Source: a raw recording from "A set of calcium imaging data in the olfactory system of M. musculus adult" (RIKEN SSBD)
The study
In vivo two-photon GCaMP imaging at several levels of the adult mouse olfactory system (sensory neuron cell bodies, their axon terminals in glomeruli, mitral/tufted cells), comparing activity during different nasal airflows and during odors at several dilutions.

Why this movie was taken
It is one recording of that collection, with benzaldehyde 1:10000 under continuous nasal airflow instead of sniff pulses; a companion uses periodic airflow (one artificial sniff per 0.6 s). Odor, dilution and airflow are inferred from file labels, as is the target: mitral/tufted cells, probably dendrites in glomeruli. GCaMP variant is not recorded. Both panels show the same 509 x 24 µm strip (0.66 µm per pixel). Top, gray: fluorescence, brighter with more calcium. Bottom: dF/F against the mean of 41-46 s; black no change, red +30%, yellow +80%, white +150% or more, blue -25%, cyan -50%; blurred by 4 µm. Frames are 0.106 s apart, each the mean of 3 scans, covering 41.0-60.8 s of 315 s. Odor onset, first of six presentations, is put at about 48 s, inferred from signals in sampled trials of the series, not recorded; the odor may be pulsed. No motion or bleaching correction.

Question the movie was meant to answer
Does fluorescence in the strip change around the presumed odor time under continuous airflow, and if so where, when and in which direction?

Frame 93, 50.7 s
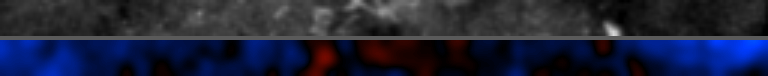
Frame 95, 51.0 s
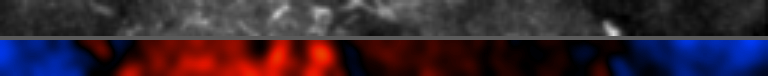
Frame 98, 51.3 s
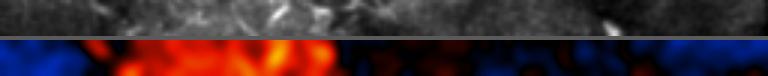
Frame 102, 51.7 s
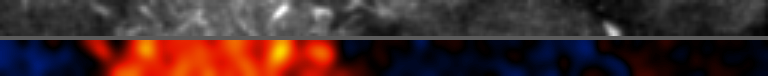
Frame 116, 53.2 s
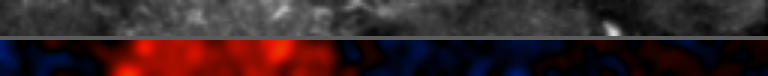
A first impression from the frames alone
One glomerular unit has a second, slow calcium phase that its burst partner does not share. Seen: two bursts and an undershoot are followed by a gradual rise from about 51.0 s. It plateaus near +40% until about 52.3 s and then decays over seconds, filling the unit to its usual border while the far-end unit, equally strong in the bursts, stays near -12% to -14%. Known: mitral/tufted tufts can be driven by prolonged receptor input, and external tufted cells and dendrodendritic excitation can prolong firing. Inference: the broad unit has a delayed, poorly synchronized drive, perhaps slow receptor input, odor lingering in the mucus or local excitation. The two phases may reflect different mechanisms. Rebound from inhibition alone is less likely, because the other two undershooting units did not overshoot.

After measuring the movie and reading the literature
One glomerulus answers an odor twice
After a short double burst and a dip, one patch of the mouse olfactory bulb brightens again about 2.3 to 2.5 seconds after its response began and fades over seconds, while three other patches that also burst do not; this was seen in both recordings available, one odor presentation each.

The cause of this second response could not be tested: no receptor signal, stimulus trace or further presentation is available, and one test I had read as favoring afferent drive did not hold fully.

What is seen is firm. Four regions of the strip burst at the presumed odor time. One of the four, the broad unit, then dips to -11%, crosses zero at 50.86 s, holds about +40% from 51.6 to 52.3 s and decays over seconds. Baseline means of similar length stay within 1%. The rise follows the unit's borders, with weaker signal in the adjoining gap process and edge profile. The far-left unit bursts harder but only climbs back toward zero; the other two do not overshoot.

The companion movie, same strip under artificial sniffs, shows it again in the same columns: 2 of 2 presentations. The match is not exact. The late rise is about half as large, the preceding dip three times deeper, and the delay 2.54 s rather than 2.33 s.

Could processing have made it? Three-scan averaging and 4 um blur cannot create a seconds-long rise confined to one unit. Both panels show it. The color panel's undeducted offset halves its apparent size, and clipping is confined to the bursts. Motion is at most 0.2 um. The 20 s excerpt limits what can be said about repetition.

As to mechanism, the companion's sniff-locked signal in the broad unit grows during the late phase, 13.9 to 18.3%, and not in the far-left unit. But in the gray panel, divided by brightness, it is unchanged, 24.6 and 24.1%. Proportional gain, or the indicator's own nonlinearity, suffices; added odor input is possible but not shown. I put afferent drive at 40%, an offset or disinhibition trigger at 25%, and a local plateau at 25%. Simple rebound is weakened because two of three dipping units did not overshoot and the deeper dip had the smaller late rise. A claim that different cells carry the two phases was tested and dropped: maps from unclipped frames do not separate them.

The nearest opened paper, PMC8059884, shows slow and prolonged glomerulus-specific glutamate signals for one odor; OFF responses and rebounds are in PMC3578271. What remains is the order burst, dip, second rise, in one region of one field. The presumed source paper and Patterson 2013 on odor afterimages could not be read, so either may already contain it.

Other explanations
1. Odor-offset response or release from inhibition, about 25%. For: it follows the end of the bursts and of the dip; OFF glomeruli and rebounds are known. Against rebound as a general rule: A and E dip without overshooting (2 of 3 dipping units), and the deeper companion dip (-35%) is followed by the smaller late rise. Delay from burst end also differs more between movies (0.85, 1.38 s) than delay from burst onset (2.33, 2.54 s), but sniff timing makes this weak.
2. Local network or intrinsic plateau (external tufted, dendrodendritic, metabotropic), about 25%. For: seconds-long decay; proportional sniff scaling is compatible with raised gain. Against: no direct test.
3. Second odor/airflow event, about 5%. Same delay in both, but no stimulus trace; only 1 of 4 bursting regions responds.
4. Different cells for burst and late phase: untested addition. A first map test looked favorable (within-phase partial r 0.46 and 0.62, cross-phase -0.13 and 0.10) but used clipped burst frames. With unclipped frames, burst-burst is 0.18, below one cross-phase value (0.30), and same-movie burst-slow is 0.42-0.57. No claim is made.
5. Motion, focus, bleaching, codec or processing: under 5%.

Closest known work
Nearest opened: PMC8059884, glutamate onto mitral/tufted dendrites. Same: glomerulus-specific time courses for one odor, including slow rises and prolonged increases returning slowly after offset. Differs: passages read do not describe burst, dip, then a second seconds-long rise. What is left as new is only that order, in 1 region and 2 presentations.
PMC3578271 (opened): OFF responses in 3% of juxtaglomerular cells and 2% of glomerular regions, rebounds after inhibition; the OFF cell shown is not a burst-then-second-rise cell.
PMC8578712 (opened): multisynaptic circuits bear on slow more than fast dynamics; metabotropic receptors cited for prolonged responses.
PMC6597857 (opened): diverse mitral/tufted latency and duration after single inhalations.
PMC7378796 (opened): sniff-locked mitral/tufted calcium.
PMC5890244 and PMC4672005 (opened): no match in passages read.
PMC3761593, Patterson 2013, 'persist as an odor afterimage' (not openable; title only, from a reference list): probably conceptually closest, not compared.

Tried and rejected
Separate cell patterns for burst and late phase: favorable with clipped frames, not supported with unclipped frames; dropped. The late map does repeat across movies after baseline brightness is regressed out (0.46; 0.39-0.51).
Sniff amplitude as proof of extra afferent drive: fails in the gray panel once divided by brightness.
Motion and focus, repeated frames and saturation, baseline null: do not explain it.
1.67 Hz rhythm in main B at baseline: 0.3-0.6% only.

